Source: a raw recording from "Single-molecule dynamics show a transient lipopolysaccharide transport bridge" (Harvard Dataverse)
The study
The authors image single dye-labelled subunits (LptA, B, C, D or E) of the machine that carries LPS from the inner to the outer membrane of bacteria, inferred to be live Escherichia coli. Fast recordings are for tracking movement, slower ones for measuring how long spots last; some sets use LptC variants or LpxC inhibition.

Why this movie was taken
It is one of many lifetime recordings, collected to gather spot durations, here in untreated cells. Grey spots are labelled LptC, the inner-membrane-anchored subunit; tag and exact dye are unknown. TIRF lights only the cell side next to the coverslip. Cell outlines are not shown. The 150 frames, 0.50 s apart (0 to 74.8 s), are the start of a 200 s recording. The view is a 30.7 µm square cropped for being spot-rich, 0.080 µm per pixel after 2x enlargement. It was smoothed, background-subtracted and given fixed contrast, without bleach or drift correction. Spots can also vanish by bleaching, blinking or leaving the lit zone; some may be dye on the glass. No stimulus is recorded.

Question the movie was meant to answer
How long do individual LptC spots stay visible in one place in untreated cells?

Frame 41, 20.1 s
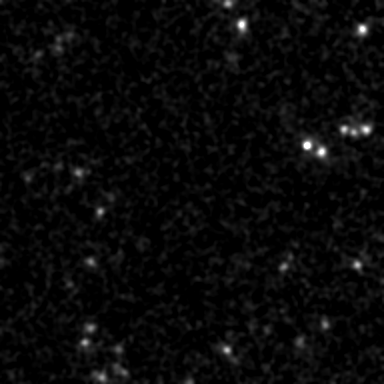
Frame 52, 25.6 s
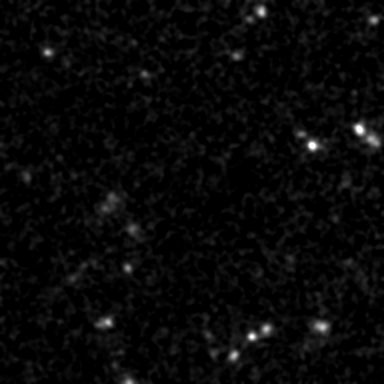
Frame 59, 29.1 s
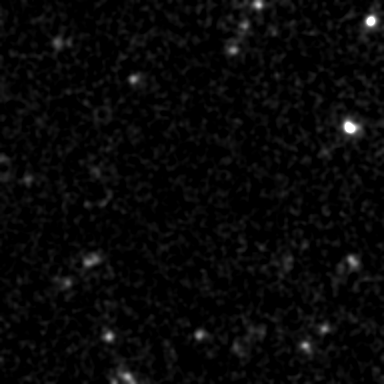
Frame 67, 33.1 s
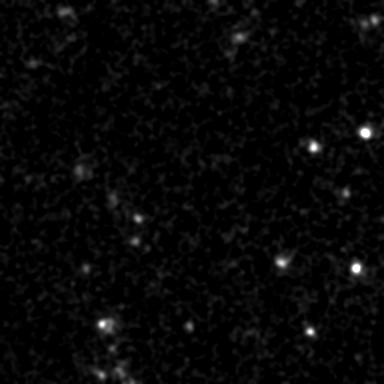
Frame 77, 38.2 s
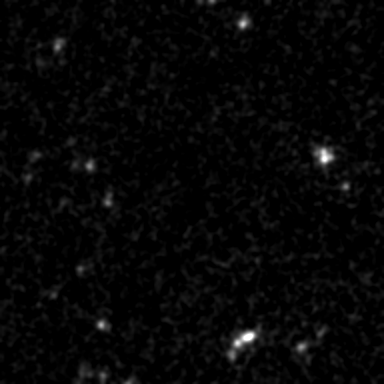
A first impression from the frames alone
A lone LptC site is relit over about 40 s within roughly 0.3 µm. Frames: a usually single spot appears at about the same place at 20.1, 21.1, 29.6, 33.1, 34.1, 43.7, 53.2, 55.2, 59.7 and faintly at 61.7 s, with dark sheets between. The notes mention the site at 21–25 and 29–33 s but not its later returns. The scatter is wider than the 0.05 µm of the probable glass dye, which favours different visits or a slightly mobile anchor over one fixed blinking dye. Later spots (65.8, 70.3 s) lie 2–3 µm away, perhaps at the other end of the cell. Inference: a reused docking site, a cell pole that retains LptC, or a small well-lit patch.

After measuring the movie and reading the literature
Returning LptC flashes look like wandering molecules
At one place in one cell, a labelled bacterial transport protein flashes on 19 separate times in about a minute, but it shifts between half-second frames instead of parking, so wandering molecules crossing a small lit patch explain it better than a reused docking site; the patch itself was not seen directly.

What could not be tested comes first: there is no outline for this cell, no fixed-cell dye, and only the first 75 of 200 s. The cause of the repeated flashing is therefore inferred from one site in one cell.

The flashing itself is real. All ten cited frames hold a spot brighter than anything in empty boxes. The reader undercounted: the patch lights up in 19 episodes, starting in the first seconds. The quoted 0.3 µm holds for the cited frames, but the full patch is wider, and only 59% of its lit frames fall within 0.3 µm.

A docked LptC should stay put. This movie contains such a spot, 3.6 µm away, which stays for nine frames with 19 x 33 nm scatter. At the site, 31 core frames scatter by about 140 nm, and in 14 consecutive pairs the spot moves 0.25 µm, close to the 0.28 µm between distant times. Spots dim away from the centre. Simulated molecules with no binding, on a rod tilted by 10 degrees, reproduce the lit fraction, scatter, steps and rarity of double spots; a flat rod does not. I chose the tilt and the number of molecules, so this shows that a small lit patch is enough, not that it exists.

Several results weigh against a simple story. Over the whole patch, consecutive positions are closer than distant ones (0.29 against 0.56 µm), which leaves room for loose retention. An earlier sign that the lit window closed at about 62 s disappeared once a neighbouring dim spot was excluded (p=0.08-0.17), and 17 of 58 recurring places in this movie also end silent. Two of 20 steps were under 50 nm, so brief stops are possible. Where outlines exist, isolated cells are usually lit along their length, which speaks against a general polar trap but also does not show small patches.

Recurring places occur in 5 of 5 other movies, including one of LptA, and most have mobile-like scatter; they are in differently labelled cells and are not exact repeats. Two spots never appear together in 48 lit frames. That permits one long-lived molecule, but several molecules would often look the same.

The nearest work opened is on TonB, confined to about 0.27 µm radius in the same membrane, and AcrB, parked or mobile depending on its outer-membrane partner. The source paper could not be opened. The result is ordinary: a place with repeat visits should not be called a docking site until steps within visits and the cell outline are checked.

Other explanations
Reused docking site, or one fixed blinking dye (together about 0.07): both need positions repeating near 20-33 nm; 31 core frames scatter 143 x 140 nm and consecutive frames move 0.25 µm. Brief docking among mobile visits is not excluded: 2 of 20 consecutive steps are below 50 nm.
Pole or membrane domain that loosely retains LptC (about 0.15): fits the patch-scale memory. In other8, with outlines, separate isolated cells such as (138,52), (180,122), (346,204) and (19,205) are lit along most of their length; the one pole-heavy isolated cell, (79,313), is mostly a nearly fixed dim spot. Other unevenly lit objects there are merged cells, so this is weak.
A single roaming molecule (about 0.3, compatible with the main explanation or with retention): 0 of 48 lit frames among frames 6-125 show two spots (dim spot excluded). But shuffling predicts only 2-3 doubles, P(0)=0.05-0.13, and 0-12% of similar boxes per LptC movie also have none; several simulated molecules often give none. Undecided.
Silence after 62 s by bleaching, departure or loss of contact: undecided; 17 of 58 recurring sites in this movie are silent in the last 25 frames.
Drift or repeated frames: rejected.

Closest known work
Nearest opened: PMC5147803 (passages read): single TonB molecules move inside a region of about 0.27 µm radius in the E. coli inner membrane. Same: motion in a region of similar size. Differs: another protein, millisecond to second tracking, and in the passages read no return visits. Left as new: one example for LptC with 19 visits, whose cause is untested.
PMC4768149 (passages read): AcrB-GFP in TIRF is stationary with TolC (D 7e-4 µm²/s) and mobile without (0.035). Same: a trans-envelope machine whose inner-membrane part parks or moves. Differs: protein; no revisits in passages read.
PMC5852019 (passages read): TolA moves freely until a colicin-made envelope link restrains it. Differs: no LptC measurement in passages read.
PMC4276291 (passages read): TIRF of an E. coli membrane protein, evanescent depth 110 nm, mobile foci without location bias. Optical setting only.
PMC10794137 and PMC13742822: opened, no match for the search terms. PMC10842706: attempted, not openable.

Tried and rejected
Closure of the lit window at about 62 s: withdrawn after excluding the dim spot (p=0.08-0.17); gain of glow on the left also not significant (p=0.10). Single-molecule test by double spots: undecided. Outline test in other8: no matching mobile polar site. Dark frames: 28 of 85 up to frame 124 exceed 2 SD, so a third hold dim or smeared signal and the episode count depends on threshold.
Processing: smoothing and saturation can blur positions, but the parked spot went through the same processing and scatters 19 x 33 nm. The one fixed contrast and background subtraction can hide dim molecules, lengthening gaps. The crop was chosen spot-rich and the reader's sparse stills made about one frame per visit look like a tight site. The projection of a curved cell into two dimensions, with TIRF, can itself make a small recurrent patch.

